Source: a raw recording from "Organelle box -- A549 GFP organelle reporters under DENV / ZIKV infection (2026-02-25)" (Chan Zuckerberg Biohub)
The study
Live A549 human lung adenocarcinoma cells, each well carrying one GFP-tagged organelle marker, were imaged in 3D every 6 hours on a spinning-disk confocal, either uninfected or infected with Dengue or Zika virus. The collection allows organelle markers and cell appearance to be compared across these conditions over time.

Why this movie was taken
It is one uninfected control field (well B4, one of two uninfected wells) for the marker ATP1B3. Left panel: GFP-tagged ATP1B3, a plasma membrane marker, as a maximum projection that may not span the whole cell depth; gamma 0.7, fixed contrast, brightest parts can saturate. Right panel: label-free phase of the same field, one plane, reconstructed from brightfield. There are only 4 frames, at 0, 6, 12 and 18 h after the first frame; 0.352 µm per pixel. No virus was added to this well; in infected wells filming began a few hours after virus addition. Cells can move, divide or detach unseen between frames. Bleaching, drift and focus are not corrected. The field was not chosen for any event.

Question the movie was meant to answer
Without virus, do the ATP1B3-GFP signal, its distribution, and the shape, number and arrangement of the cells change over 18 h, and if so how?

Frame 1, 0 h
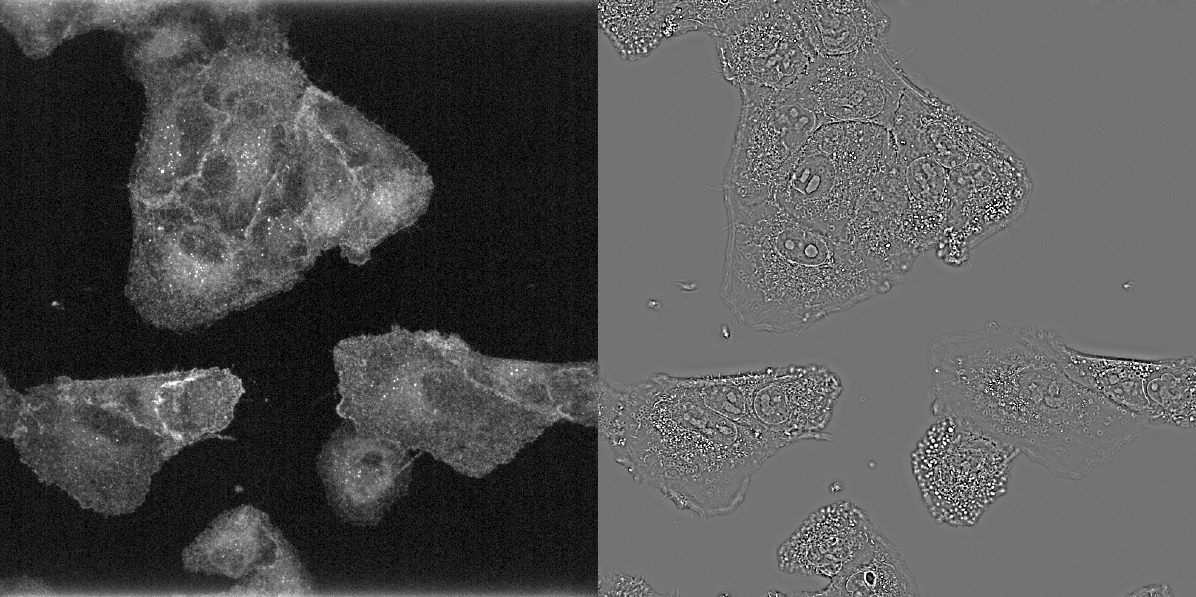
A549 cells are epithelial-like lung carcinoma cells, and here they sit in islands with free space around them, so they have room to spread, migrate and divide. Their tagged protein, ATP1B3, is the β3 subunit of the Na⁺/K⁺-ATPase. In other work, β subunits assemble with the catalytic α subunit in the ER and help deliver it to the surface, where the pump exports three Na⁺ and imports two K⁺ per ATP, sustaining the ion gradients that set cell volume and membrane potential. This uninfected well asks how much the marker and the cells change without virus.

The cells now look attached and well spread. ATP1B3 covers their surfaces and outlines their ragged free edges and fine protrusions. It is strongest along some cell-cell borders, notably in the small group in the close-up; two apposed membranes seen edge-on could explain this without local enrichment of the pump. Scattered puncta, clustered beside the nucleus in several cells, are probably endosomes, lysosomes or secretory carriers, while nuclear regions are dimmer. Phase shows intact nuclei with prominent nucleoli and granular cytoplasm. One compact cell beside a broad, thin neighbour is packed with refractile granules, perhaps lipid droplets or vacuoles, so the cells already vary before any comparison. No clear mitotic figure is visible.

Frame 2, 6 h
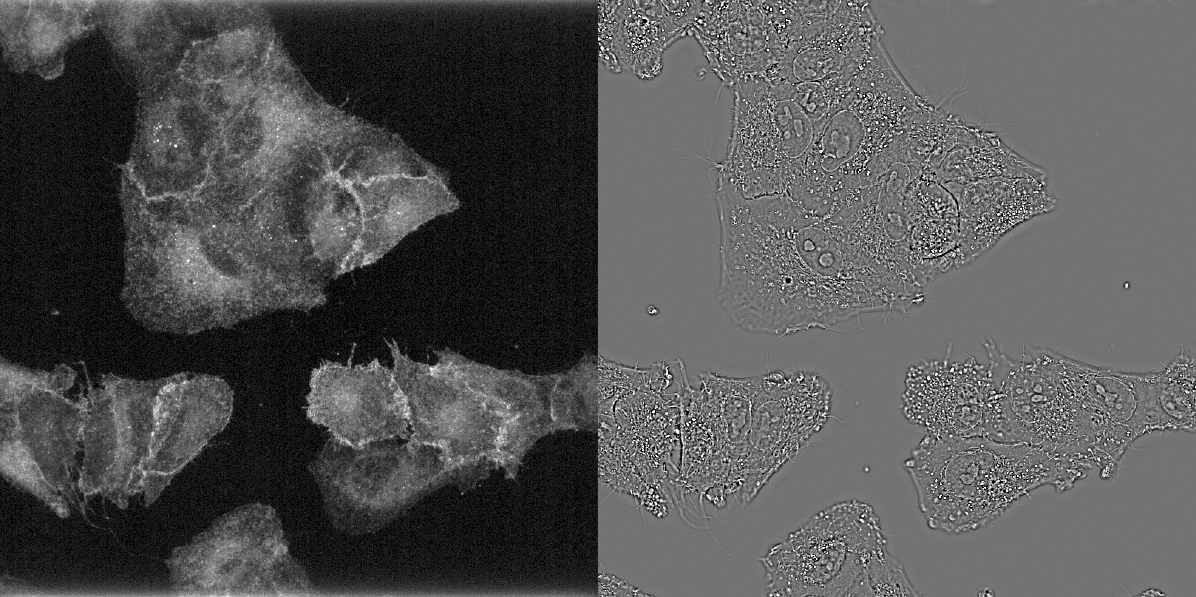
The broad, thin cell has probably divided between frames. Its place is now held by two compact cells of similar ATP1B3 brightness, and that cluster has gained one visible nucleus, from four to five. Their ruffled edges, thin protrusions and gapped border would fit daughters respreading; in other epithelial cells, daughters refill the mother's footprint along retraction fibres (PMC7614879). With no mitotic figure caught, a neighbour moving in remains possible. The left-hand group may have done the same, as narrower cells separated by a cleft with trailing fibres replace its broad cell, but some nuclei are hidden there and simple retraction would leave similar fibres.

ATP1B3 stays at the surface and stands out along these ruffled edges and along the borders at the large island's tip, while the left group's brightest border dims. Taller, folded or overlapping membrane stacks more signal in projection, so this need not mean more pump. Bright puncta fall from about 44 to 30 per 10,000 µm² of cell although the average signal over the cells holds steady, so altered trafficking is likelier than simple bleaching; projection depth could still contribute.

The large island's underside barely moves while its tip advances about 9 µm and its cells rearrange. The compact granular cell appears to have spread and become less refractile, whereas one of the new compact cells is now packed with similar granules. The granular look therefore probably accompanies a compact, tall shape, though the cells were not tracked between frames.

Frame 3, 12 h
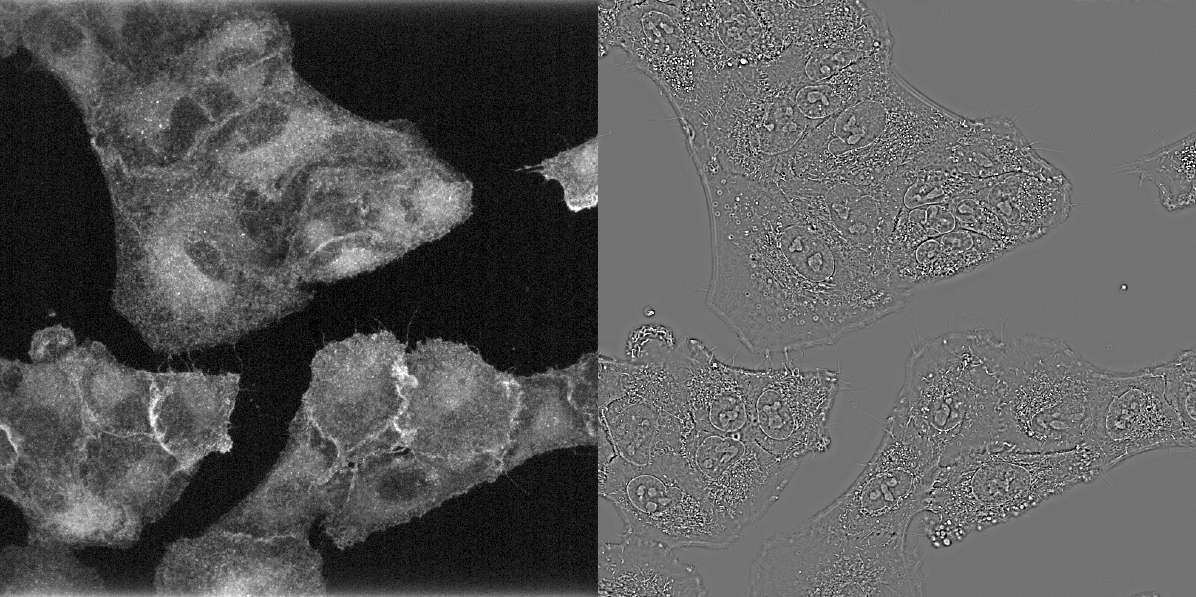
The A549 islands are closing the gaps between them, and cells now cover about 58% of the field, up from 44%. A spread cell joins the lower right cluster to cells below it, and the large island, already linked to the cells at its upper left, fills much of the notch between them. Its underside has advanced, and fine protrusions now span the last few micrometres to the left-hand group. Protrusive spreading and migration, probably Rac/Arp2/3-driven, would do this. A new cell with a narrow, fibre-trailing end has entered at the right edge, so immigration does add cells here. The ruffled cell has flattened and lost its granular look, supporting the idea that it was respreading, without proving division.

The left-hand group has closed its cleft and become a more continuous sheet. More nuclei are visible there, and about seven small ones crowd the large island's tip. Division, inward movement or clearer focus could explain the increase; two abutting nuclei with no ATP1B3 border between them may instead belong to one binucleate cell.

ATP1B3 remains at the surface, but its brightest borders have shifted: most at the tip have faded, while one in the left group and one in the right cluster are stronger. Average signal over the cells rises only slightly, so this fits contacts folding and flattening better than a general change in pump abundance. Refractile blebs on two cells may be ruffling, a retracting rear, local stress or early death, yet their neighbours look intact.

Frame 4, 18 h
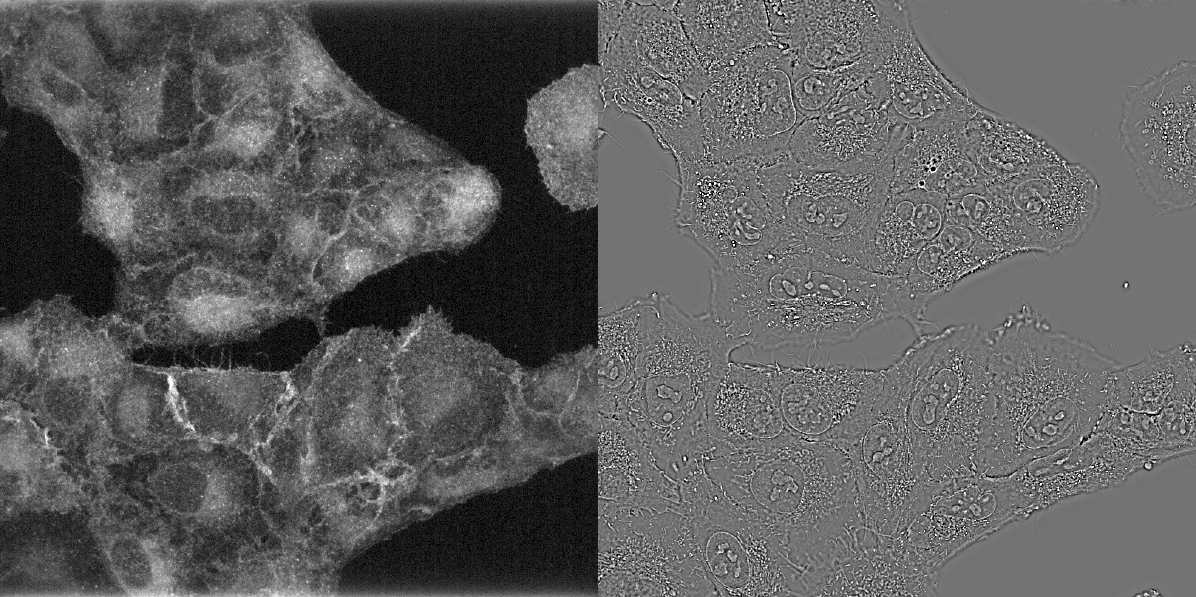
The uninfected A549 islands have joined into one connected sheet covering about 71% of the field, as the left-hand group now meets the right cluster and both touch the underside of the large island. These two contacts enclose a slit that has not yet closed. Fine ATP1B3-labelled protrusions still cross it; such filopodia probably help opposing edges find each other before cadherin-based adhesion, though some could be retraction fibres. The separate cell at the right edge has replaced its narrow, fibre-trailing end with a broad lamella, either by spreading or by moving further into view.

Roughly 33 nuclei can now be made out, against about 18 at 0 h. A reported A549 doubling time of about 24 h (PMC7781920) predicts a 1.7-fold rise in 18 h, so division could supply most of the increase, with immigration adding some, though no mitosis was caught and focus hides some nuclei. The blebs noted at 12 h are no longer visible and nearby cells look intact, so recovery, detachment or movement is possible. Small refractile beads line a spread cell's free margin in the right cluster, but damage has not spread.

ATP1B3 marks the new left-right contact with a folded, bright border, and another bright, looped border has appeared at the lower side of the right cluster. The left group's bright border persists, while the right cluster's earlier one has dimmed. Over 18 h, then, ATP1B3 stays at the surface while its pattern follows contact remodelling and crowding, a baseline for infected wells.

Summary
A549 cells form epithelial islands that expand by spreading, migrating and probably dividing. In other work, β subunits help deliver the Na⁺/K⁺-ATPase to the plasma membrane, where the pump maintains ion gradients and cell volume (PMC8192048); pump activity was not measured here. At 0 h, spread cells occupy separate islands, with ATP1B3 on their surfaces, along some borders and in scattered puncta. By 6 h, two compact, ruffled cells replace one broad cell, probably after an unseen division, and the granular cell below them appears to have spread. Puncta are fewer, while borders at the large island's tip stand out. By 12 h, those borders have mostly faded, the left group has closed its cleft, the right cluster has joined cells below it, and a new cell has entered at the right edge. Two cells carry blebs. By 18 h, the left and right groups form a continuous lower sheet that touches the large island on both sides of a remaining slit. More nuclei are present throughout, fitting division plus immigration.

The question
The movie answers this largely for one field. Without virus, ATP1B3 keeps its surface location in all four frames, and its average signal over the cells ends where it began, staying within about 13% in between. Its brightest borders change: the left group's is bright at 0 h, dimmer at 6 h and bright again at 12 and 18 h; the tip borders stand out at 6 h and fade by 12 h; the right cluster's peaks at 12 h. Bright puncta fall from about 44 to 30, 22 and 20 per 10,000 µm² of cell; after 6 h their number stays near 50 to 60 while the cell area grows. Cells cover 41, 44, 58 and 71% of the field, visible nuclei rise from roughly 18 to 33, and separate islands become a connected sheet. Three other uninfected fields, from both wells, also fill in and lose puncta density, while their average signal ends between 19% lower and 6% higher. Total abundance remains unresolved because projection depth, bleaching and focus matter, and six-hour gaps hide divisions and paths.

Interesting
1. Bright ATP1B3 borders come and go. Cells may temporarily fold or overlap membrane while contacts remodel, or may recruit pump to young contacts. The change is clear; folding seems likelier, with moderate confidence, since average signal hardly changes. Imaging full-depth stacks every few minutes with a second membrane marker would separate membrane amount from pump enrichment.

2. ATP1B3 puncta become sparser while average signal does not fall, so bleaching alone is an unlikely cause. Cells may be recovering from plating or handling, with altered endosomal traffic, or puncta may simply be spread over more cell area after 6 h. Confidence is low to moderate, as focus or projection depth could contribute. The granular look behaves differently: it fades in one cell by 6 h, appears in a newly compact one and is lost there by 12 h as that cell flattens, so it probably follows cell shape. Rab or lysosome markers, plus wells first imaged at later times, would test the traffic idea.

3. Cells at the large island's tip become crowded, from three clear nuclei at 0 h to about seven small, close ones by 12 h, while the tip itself advances about 24 µm over 18 h. Local division, inward movement or failed cytokinesis could build this crowding; one close pair of nuclei shows no ATP1B3 border between them, and another uninfected field contains a multinucleate cell. No mitosis was caught here, but a dividing cell in another field of this well and a rounded pair in the other uninfected well show that division continues. The crowding is fairly clear, its cause uncertain. A nuclear marker with frequent imaging would distinguish these, and a mitotic inhibitor would test the need for division.

